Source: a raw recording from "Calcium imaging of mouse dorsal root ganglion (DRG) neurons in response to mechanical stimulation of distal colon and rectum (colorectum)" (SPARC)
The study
The authors image dorsal root ganglia (DRG) ex vivo, still connected to the mouse colorectum, while the colorectum is distended, sheared by fluid flow or exposed to chemicals, to characterise its sensory neurons and map where they lie.

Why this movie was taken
It is one of many recordings covering ganglia from T12 to S1. This is the L1 DRG of a male mouse (25.8 weeks, saline group). The file name indicates mucosal shear, fluid flow along the colorectal lining; onset times are not recorded. VGLUT2 sensory neurons express GCaMP6f (brighter when calcium rises); only a small share of a ganglion's neurons serve the colon. Widefield. Top: fluorescence, reduced in size. Bottom: same field, aligned, each spot's rise over baseline relative to its surroundings (black none, white 4%), lightly smoothed; it hides whole-field changes, and focus shifts, movement or debris can light it up. 175 frames, 0 to 34.8 s, one in 12 of 2100 kept, so brief events may be missed. Scale not recorded; the record's frame rate does not fit this file. Not chosen for its content; it may be uneventful.

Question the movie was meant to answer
Do any neurons in this ganglion change their calcium signal during mucosal shear, and if so, which and when?

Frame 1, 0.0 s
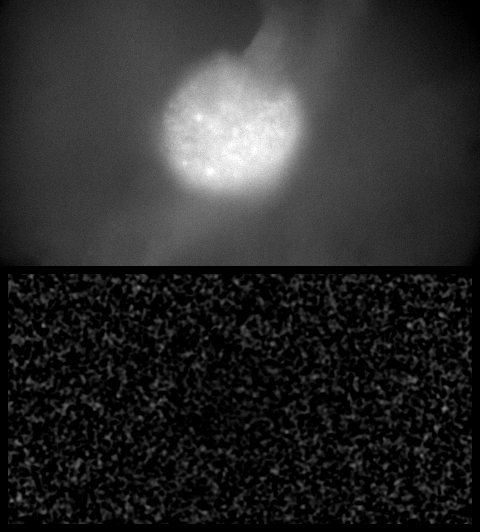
The L1 dorsal root ganglion is at rest, or at least no neuron stands out as active. It houses the cell bodies of pseudounipolar sensory neurons, each with one axon branch reaching the periphery and another entering the spinal cord; here the rounded, densely packed ganglion sits between paler bands, probably its spinal root and nerve. Most VGLUT2 neurons in a lumbar ganglion serve skin, muscle or other organs, so only a few should have endings in the colorectum.

Flow along the mucosa should deform those endings, open mechanosensitive channels and, if depolarisation reaches threshold, send spikes toward the cord. When spikes also invade the soma, voltage-gated calcium channels open and GCaMP6f brightens within tens to hundreds of milliseconds, then decays more slowly. A responder should therefore appear as a soma-sized flash inside the ganglion.

The general glow is resting GCaMP6f fluorescence summed through the ganglion's depth, which blurs most somata together. A few small bright spots toward one side could be neurons with high expression or calcium, unhealthy cells, or autofluorescence; brightness alone does not show firing. The change map holds only fine noise, inside the ganglion and out, with no soma-sized rise. Whether flow has begun is unknown.

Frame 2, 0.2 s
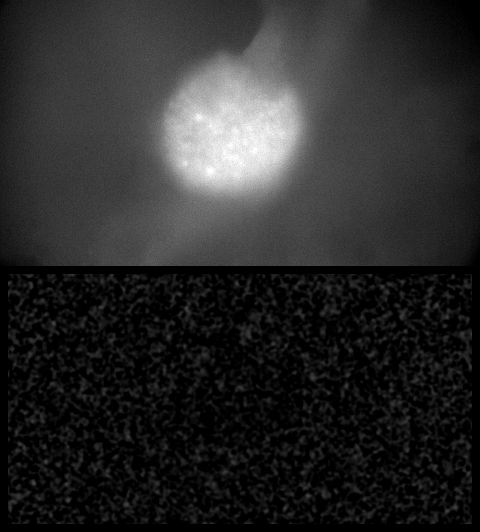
The ganglion's neurons stay quiet across this first fifth of a second: no soma-sized calcium rise appears, and the change map still holds only fine grain that is no stronger inside the ganglion than in the tissue around it. The few bright spots keep their places and brightness, so none is caught in a fresh transient, although so short an interval cannot separate steadily high calcium from high expression or autofluorescence.

GCaMP6f would probably have begun to brighten if a strong burst had invaded a soma in this window. A single spike may lift it too little to show through the out-of-focus glow of neighbouring cells. The silence therefore argues against vigorous firing in the neurons resolved here, but not against sparse spikes or activity in deeper cells, and it says nothing yet about shear sensitivity because flow may not have started.

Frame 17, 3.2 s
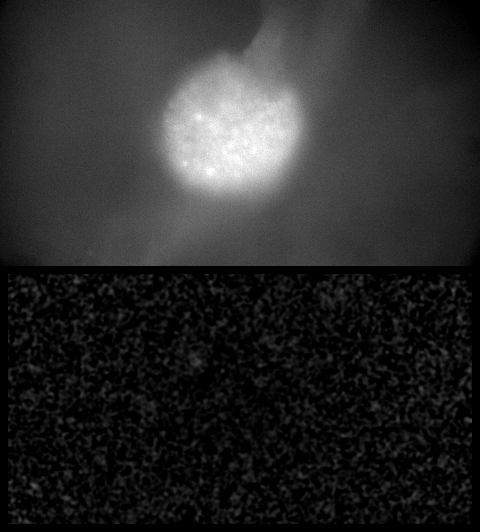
One neuron in the ganglion takes in calcium: a compact, soma-sized rise just inward of the brightest spot, toward mid-ganglion, is up by 1.0 s, peaks at 1.6-1.8 s near 2-3% over its surroundings, and fades by 2.4 s. Its size matches the steady bright somata, it lights and dims within about a second, and it stays in one place, so a few spikes invading that soma, followed by calcium clearance, explain it better than noise. Tissue movement is under a fifth of a pixel and would change this site by only about 0.2%.

A second, broader and weaker patch near the ganglion's margin, on the upper-root side of the upper bright spot, is raised through most of 0.4-3.2 s by less than 1%. It could be a blurred soma, but a slight focus difference could do the same.

The bright spots hold steady, which fits high expression, sustained calcium or autofluorescence. Nothing yet marks the start of flow, so the compact transient is probably spontaneous; its neuron need not serve the colon at all.

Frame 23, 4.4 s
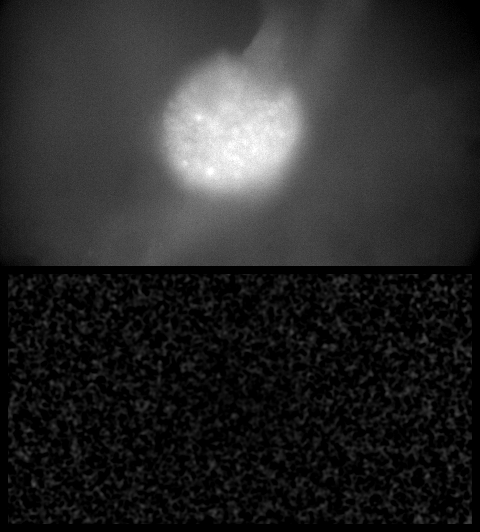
The neuron just inward of the brightest spot takes in calcium again. Its compact rise reappears at 3.6 s, is strongest at 3.8 s at about 2%, and is gone by 4.2 s. A second brief rise at the same soma-sized place makes noise very unlikely and fits another short burst of a few spikes, followed by calcium being pumped out. Because it recurs before any sign that the stimulus has started, it looks like spontaneous firing. Neurons of the same kind of ganglion can fire without a stimulus, and this one may innervate any target of L1.

The broader marginal patch is clearest at 3.2 s, then weakens over about a second and is gone by 4.4 s without strengthening. Its low amplitude and diffuse outline still suit a slight focus or tissue shift as well as a blurred soma.

The other resolved neurons stay at baseline. The map's grain is weaker over the ganglion than over the dimmer tissue around it, as expected if noise is a smaller fraction of a brighter signal.

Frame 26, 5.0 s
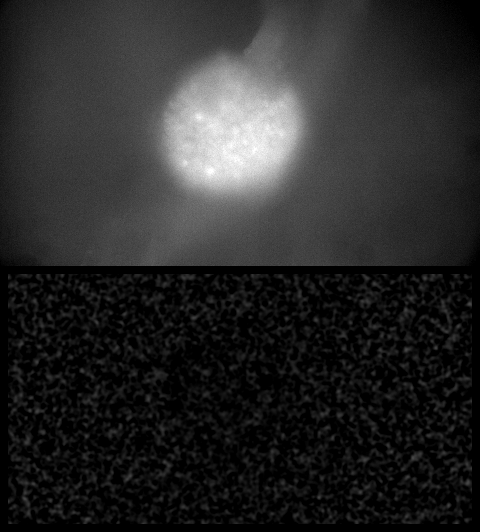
Flow along the mucosa probably starts at about 4.6 s. The whole field, ganglion and surrounding tissue alike, dims abruptly by roughly 2-3%. Tissue without sensory somata dims too, so this is not calcium leaving the neurons. The same ganglion's other shear recording dims at the same moment, and its distension recordings show four dimming steps of about 5 s that deepen in turn, as a rising pressure series would. The step therefore probably marks the stimulus acting on the bath, tissue or light path.

No soma responds in the first 0.4 s. The neuron inward of the brightest spot, active shortly before, is at baseline, and the marginal site does not recover. A mucosal afferent should fire a brief burst when light stroking begins, but such afferents are rare in the splanchnic supply that reaches L1, about 4% of mechanosensitive units in mice [PMC6288476]. Immediate silence across the resolved neurons is therefore unsurprising, and the window is too short to exclude a slower response.

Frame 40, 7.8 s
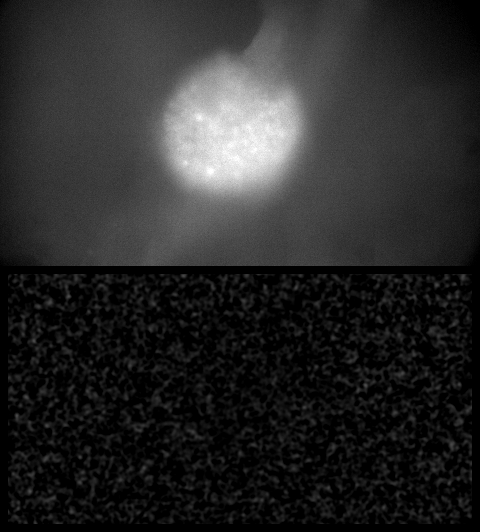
One neuron between the upper bright spot and the brightest one may take in a little calcium at 6.2-6.6 s, about 1.6 s after flow probably began. The patch is soma-sized but faint, well under 1%, and gone by 6.8 s, so a spike or two in a soma below focus is plausible but not established. The neuron inward of the brightest spot, which fired before the field dimmed, stays silent throughout, so flow does not visibly excite it.

The field keeps its lower brightness, consistent with flow continuing. No other soma builds and decays. The strongest flecks lie well outside the ganglion; the one at 6.0 s returns at the same place at 7.2 s, so it is more likely a fixed speck or debris than firing.

Rapidly adapting afferents could have fired one short burst at onset and been missed between sampled frames. Slowly adapting afferents held active by flow should have kept somatic calcium up long enough to be caught, and none did.

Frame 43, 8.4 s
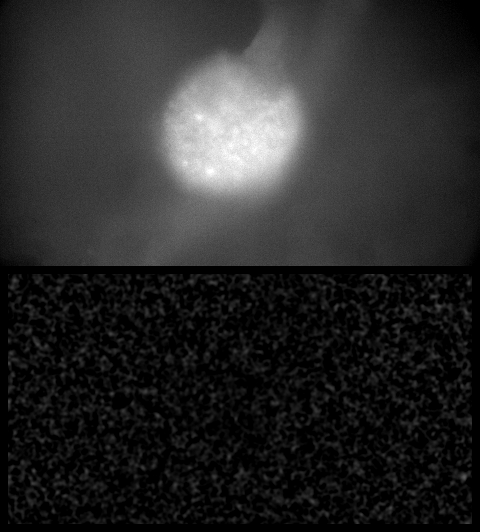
The ganglion's neurons did not visibly change from 7.8 to 8.4 s: no soma brightens across successive frames, and the bright spots hold their intensity. The one fleck that stands out slightly at 8.4 s lies far from the ganglion, where there are no sensory somata, so it is probably noise or debris rather than calcium entry.

A burst strong enough to open many somatic calcium channels should have lifted GCaMP6f in at least one of these closely spaced frames, because the indicator's decay usually outlasts the gap between them. The resolved neurons therefore probably did not fire vigorously here, though isolated spikes or activity in deeper, blurred cells would go unseen. The field is still at the lower brightness it reached at 4.6 s, so flow is probably running; the quiet then fits shear too weak for these neurons, endings that have already adapted, or few colonic afferents in focus.

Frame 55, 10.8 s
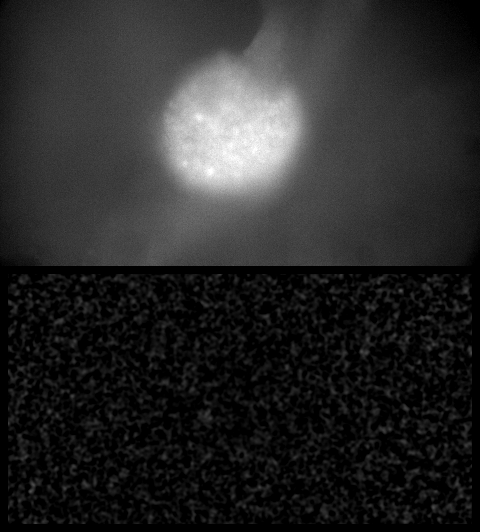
One neuron between the upper bright spot and the brightest one is probably taking in a little calcium. Its faint, soma-sized patch appears at 9.6 s and stays through 10.8 s, at about 0.7% over its surroundings. It lies where a similar faint rise showed at 6.2-6.6 s, and it is not the marginal site watched at the start.

Persistence at one place among sensory somata over more than a second makes random noise unlikely. It fits a few scattered spikes invading a cell slightly below focus, its GCaMP6f signal diluted by its neighbours' glow. Movement is a poor explanation, because the tissue shifts by less than a tenth of a pixel here and the bright spots keep their sharpness. The slow, low rise is not the sharp onset expected of a vigorous burst.

The neuron rises about 5 s after flow probably began, so flow could be driving it slowly, perhaps through chemical or muscular effects, but coincidence with spontaneous activity is as likely. The other resolved neurons remain at baseline.

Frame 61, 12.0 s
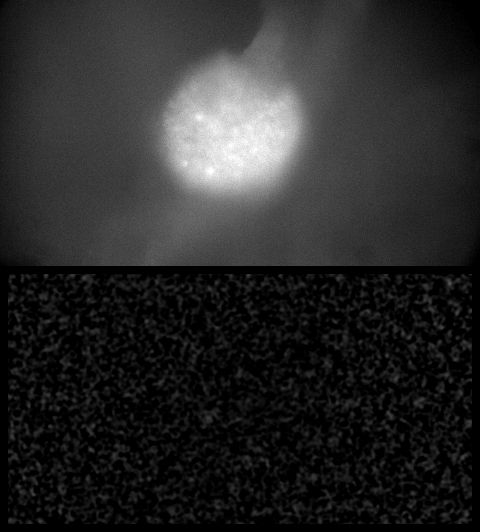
The neuron between the upper bright spot and the brightest one keeps its calcium slightly raised throughout 10.8-12.0 s. Its faint patch stays in place in every sampled frame and is strongest at 11.6 s, with no decline by 12.0 s. This is the highest sustained level it has reached.

A rise of under 1% held for more than two seconds fits scattered spikes that top up calcium about as fast as the cell clears it, in a soma below focus. A single vigorous burst should instead have risen sharply and then decayed. Movement does not account for it: the bright spots keep their sharpness and the tissue barely shifts.

It is probably a weakly active neuron, but it is not shown to be shear-sensitive, since it began about 5 s after the likely onset of flow and a mucosal afferent would be expected to burst promptly. Apart from a possible single-frame flicker at 11.8 s in the neuron inward of the brightest spot, the other resolved neurons stay near baseline.

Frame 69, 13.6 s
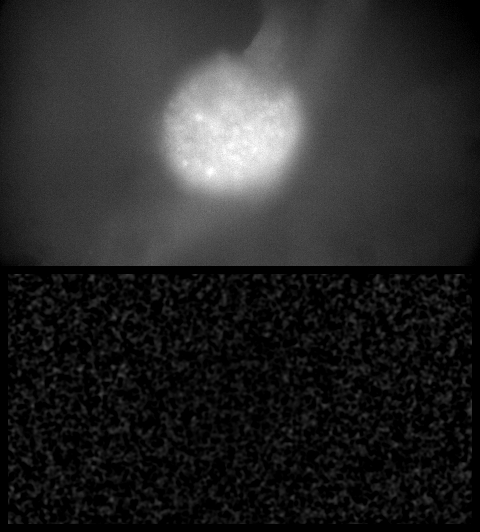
The neuron between the upper bright spot and the brightest one returns to baseline. Its faint patch is still clear at 12.2 s, just detectable at 12.4 s, lost in the grain by 12.6 s, and has not come back by 13.6 s. No other soma in the ganglion shows a rise that lasts.

The episode therefore ran for about 2.8 s, from 9.6 to 12.4 s, at well under 1% and without a sharp peak. It fits a run of a few spikes in a cell below focus that then stopped, after which calcium was pumped out and buffered and GCaMP6f dimmed within a few tenths of a second. The tissue does not move when the patch goes, so a relaxing focus shift is a weaker explanation.

The field is still at its lower level, so flow probably continues while the neuron falls silent. That argues against an afferent driven tonically by shear, and leaves spontaneous firing or an adapting response as the main readings.

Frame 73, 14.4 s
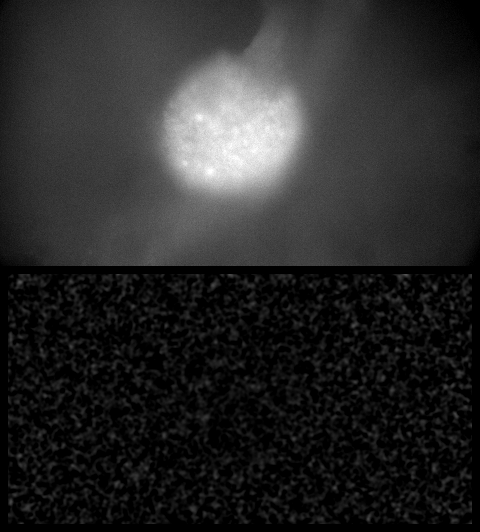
The neuron between the upper bright spot and the brightest one may be active again. Its faint patch returns at 14.2 s and is still there at 14.4 s, at the same place and about the same low level as before. A renewed spike or two in a soma below focus would do this, and the return to one site makes noise less likely, although the rise barely clears the grain.

The bright spots are no softer than usual, so a focus shift is not needed to explain it. Elsewhere in the ganglion no soma shows a rise that builds and decays.

The field remains at its lower brightness, so flow probably continues unchanged. A faint rise with no change in the stimulus fits intermittent spontaneous firing at least as well as a response to shear.

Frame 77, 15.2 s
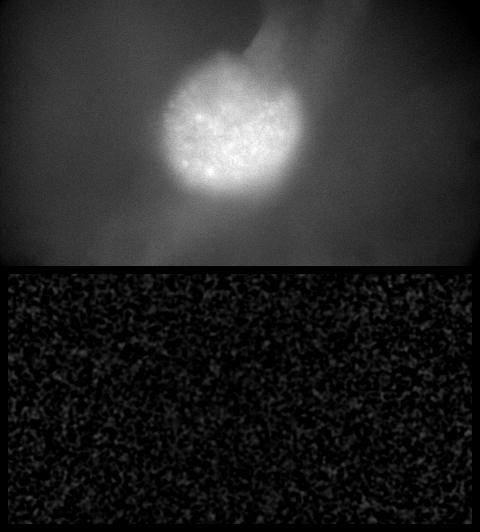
The ganglion's neurons stay close to baseline from 14.4 to 15.2 s. The neuron between the upper bright spot and the brightest one does not build on its faint patch at 14.4 s: the site merges with the grain from 14.6 s and stays there. A rise this weak needs little calcium, so one or two spikes could be cleared within a few tenths of a second; noise remains possible for so small a signal.

No other soma brightens across successive frames, and the bright spots keep their contrast. The field is still at the lower level reached at 4.6 s, so flow has probably been running for about ten seconds. The resolved neurons are not firing vigorously under it, which fits the scarcity of mucosal afferents reaching the thoracolumbar ganglia, or endings that adapted early.

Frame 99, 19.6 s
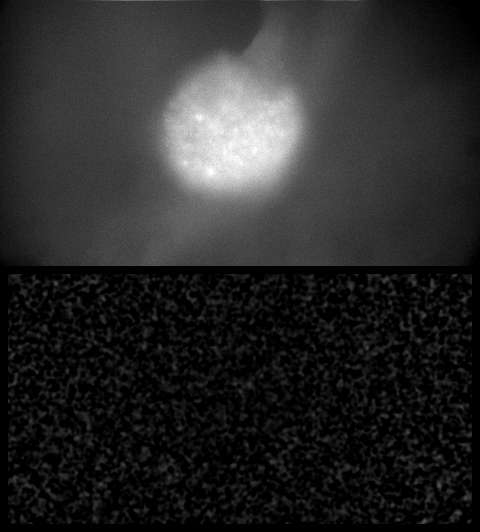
A neuron near the middle of the ganglion, deeper in from the upper bright spot, takes in calcium. Its compact, soma-sized rise stands out from 16.4 s, peaks at 16.8 s at about 1% over its surroundings, dips, rises again around 17.8 s and fades by 18.8 s, then returns weakly at 19.4-19.6 s. A rise that stays in one place for about two seconds, with repeated peaks, fits several short groups of spikes whose GCaMP6f signals overlap. Tissue movement would change this site by only about 0.1%.

Just before it, at 15.6-16.2 s, the neuron between the upper bright spot and the brightest one is faintly raised again, and a small rise appears beside the neuron inward of the brightest spot, probably in an adjacent cell.

The mid-ganglion neuron starts about 12 s after flow probably began, with no visible change in the stimulus. Mucosal afferents usually fire a brief burst when touched [PMC6288476], so spontaneous firing, or a slow indirect effect of flow, is likelier than direct sensing of shear. The other resolved neurons stay at baseline.

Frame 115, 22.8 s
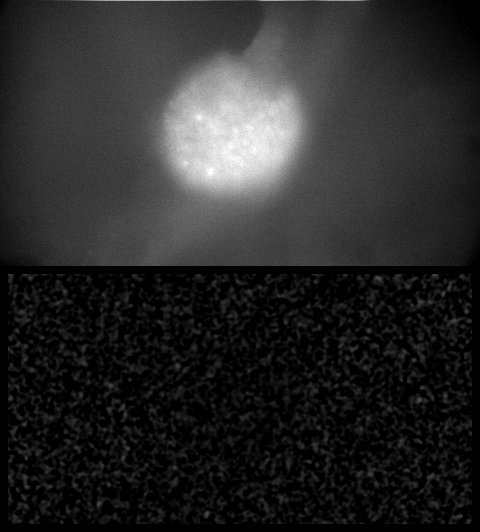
The mid-ganglion neuron remains intermittently active. After its weak rise at 19.6 s it lights again at 20.6-20.8 s and briefly at 21.4 s, always at the same soma-sized place, then is quiet to 22.8 s. Small rises separated by a second or so suit occasional spikes or short groups of them, each cleared before the next, rather than a sustained train.

The neuron between the upper bright spot and the brightest one shows nothing here, so its earlier faint episodes look intermittent too. The steady bright spots fit a constant state, whether high expression, high resting calcium or autofluorescence. The slightly stronger fleck at 22.8 s lies well outside the ganglion, so it is probably noise or debris.

The field is still at its lower level, so flow probably continues. The mid-ganglion neuron's on-and-off activity does not follow any visible change in the stimulus, which favours spontaneous firing, although an irregular response to steady flow cannot be excluded.

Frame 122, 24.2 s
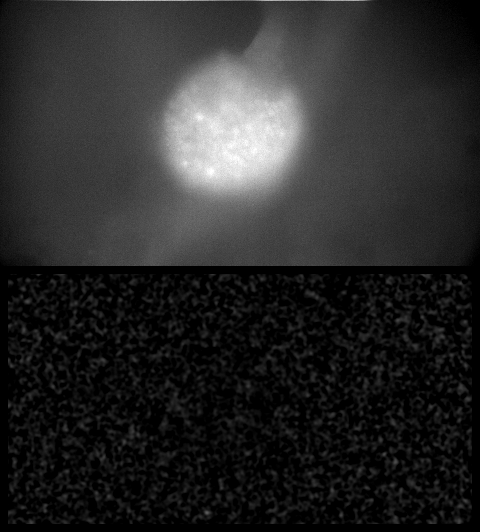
The ganglion's neurons stay close to baseline from 22.8 to 24.2 s. At 24.2 s the mid-ganglion neuron becomes faintly visible again, which could be the start of another small calcium rise. A loose patch just inside the margin beside the upper bright spot is weaker and already present at 24.0 s; it barely clears the grain and could be slight tissue movement or noise. The neuron between the upper bright spot and the brightest one shows no rise.

A small fleck well outside the ganglion persists but creeps slowly across the field, so it is drifting debris and not a cell.

The field remains dimmed, so flow has probably been running for nearly 20 s. No resolved neuron is held active by it, which argues against a slowly adapting response to shear among them.

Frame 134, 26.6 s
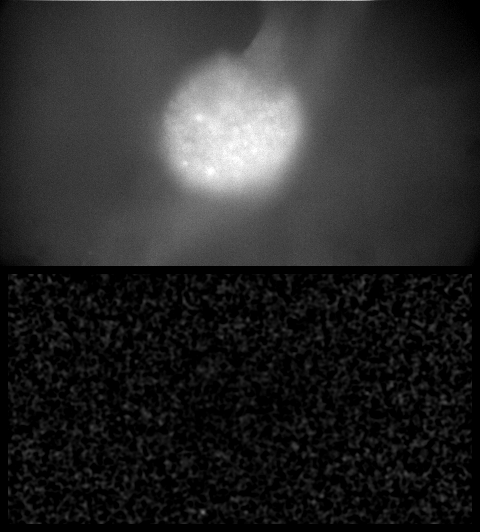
Flow probably stops at about 26.6 s: the whole field, ganglion and surroundings alike, brightens abruptly almost to its level before 4.6 s, and the tissue shifts by about a tenth of a pixel. As with the earlier dimming, the change includes tissue without sensory somata, so it is not calcium entry. It would make the flow about 22 s long.

Before that, the mid-ganglion neuron stays intermittently active, with a faint rise at 24.2-24.8 s and another at 25.6-26.0 s, clearest at 25.8 s. The neuron inward of the brightest spot may flicker at 24.8-25.0 s. The patch beside the upper bright spot at 24.2 s does not develop.

The weak patch at 26.6 s, on the upper-root side of the upper bright spot, arrives with the brightness step and the shift, so those explain it better than calcium entry. The rises seen under flow were small and scattered in time, and none was sustained.

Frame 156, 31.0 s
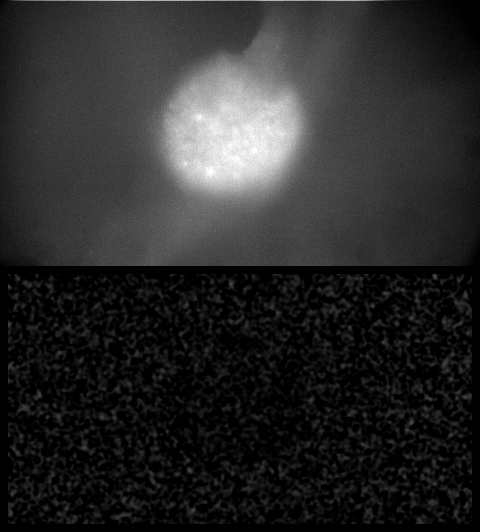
The mid-ganglion neuron takes in calcium again, just after flow has probably stopped. Its compact rise is present at 27.0-27.6 s, strongest at 27.4 s, returns at 28.0-28.4 s, and is weakly back at 29.4-29.6 s before merging with the grain. At about 1% over its surroundings, with repeated small peaks at one soma-sized place, it fits short groups of spikes and clearance between them. Since the neuron was flickering in the same way before the field brightened, its continued activity argues against flow as its driver, though a response to the end of flow could add to it.

A small, sharp rise at 28.0-28.6 s beside the neuron inward of the brightest spot is probably an adjacent cell, at the place that rose around 15.6-16.2 s.

The field falls again slightly around 28.4 s, in tissue and ganglion together, and then stays there, so part of the stimulus or bath may still be settling. The neuron between the upper bright spot and the brightest one stays silent, and no resolved neuron fires strongly.

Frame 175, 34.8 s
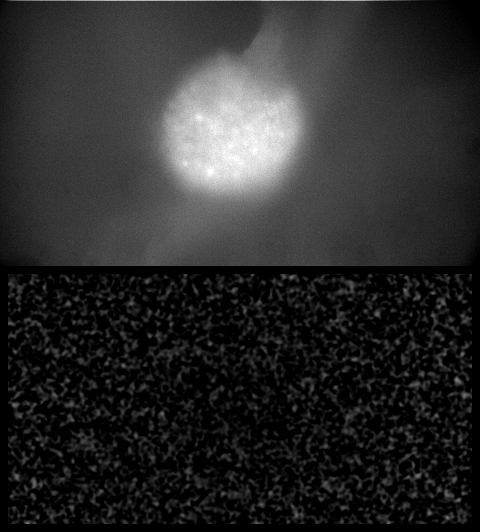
The ganglion's neurons end the recording near baseline. From 31.0 to 34.8 s the mid-ganglion neuron is quiet, as are the neuron between the upper and brightest spots and the one inward of the brightest spot. A small fleck inside the ganglion at 32.8-33.0 s lasts only two sampled frames and cannot be told from noise. A faint smudge at 34.2 s lies beyond the ganglion, over a pale band with no expected somata. The coarser grain at 34.8 s spans the whole field and matches the first frame, so it comes from smoothing over fewer frames at the ends, not from widespread calcium entry.

The bright spots stayed steady to within about 1% for nearly 35 s, which fits high expression, high resting calcium or autofluorescence better than transients.

The answer is that a few neurons changed calcium weakly, but none did so in step with the probable flow from 4.6 to 26.6 s. They are best read as probably spontaneously active. Sparse spikes, brief onset bursts and deep cells could still be missed, so shear sensitivity elsewhere in the ganglion is not excluded.

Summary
The L1 ganglion holds the cell bodies of sensory neurons whose axons run to the periphery and the spinal cord. Flow over the colorectal lining should deform the few colonic endings. If spikes follow and invade the soma, calcium entry brightens GCaMP6f within a fraction of a second, then the signal decays more slowly.

Over 34.8 s the ganglion stayed mostly at rest, but a few neurons showed small calcium rises at fixed, soma-sized sites. The neuron just inward of the brightest spot rose by about 2-3% at 1.0-2.2 s and again at 3.6-4.0 s. The neuron between the upper and brightest spots rose by under 1%, faintly at 6.2-6.6 s, then at 9.6-12.4 s, and briefly at 14.2-14.4 and 15.6-16.2 s. A mid-ganglion neuron rose by about 1% at 16.4-18.6 s and flickered until 29.6 s. A broader patch near the margin at 0.4-4.0 s may be a blurred cell or a focus effect. The few bright spots kept their intensity throughout.

The whole field dimmed by about 2-3% at 4.6 s and brightened again at 26.6 s, cells and surrounding tissue together. This is not calcium. It probably marks flow turning on and off.

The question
Yes, some neurons change their calcium signal, but none can be called a shear responder. The clearest transients, at 1.8 and 3.8 s, come before the probable start of flow, and that neuron is silent just after it starts. The mid-ganglion neuron starts about 12 s into the probable flow and continues after its end. The neuron between the upper and brightest spots is the only one confined to the flow period, starting about 1.6 s into it, but it is the weakest. Its site also rises soon after the dimming step in the other shear recording of this ganglion, yet in one distension recording it rises before the first step and in the other mostly after the last. The other two sites are active at varying times in the other recordings too. Spontaneous firing therefore fits best, with the third neuron a doubtful candidate. In an S1 ganglion of another mouse, prepared the same way, several neurons brightened far more strongly in the seconds after a similar dimming, so strong responses would have shown. Single spikes, brief onset bursts between kept frames and deep cells could still be missed.

The weak result agrees with known anatomy. L1 receives colonic afferents through the splanchnic pathway, where mucosal afferents are only about 4% of mechanosensitive units in mice and muscular-mucosal afferents are absent; both are common in the pelvic pathway [PMC6288476].

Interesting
First, the same few sites are active in the shear and distension recordings of this ganglion, at times that mostly ignore the stimulus. They may be neurons that fire spontaneously in the isolated tissue, perhaps serving skin or muscle, or stressed by dissection. I am fairly sure the sites are real and not sure why they are active. Blocking conduction with lidocaine on the nerve, then on the ganglion, would show whether the activity starts in the endings or the soma.

Second, the stepwise dimming follows the stimulus in several recordings; in the distension series it comes in four steps of about 5 s that deepen in turn. Pressure or flow probably alters the bath level, tissue position or light path. Recording the valve signal alongside the images would test this and give exact onset times.

Third, a few soma-like spots stayed bright for the whole recording. They could be neurons with high expression, high resting calcium or injury, or autofluorescent material. Imaging at a calcium-insensitive excitation wavelength, a viability dye and a closing potassium challenge would help separate these. The full 2100 frames, with repeated, time-stamped flow and retrograde colonic tracing, would test whether the neuron between the upper and brightest spots is a colonic afferent.

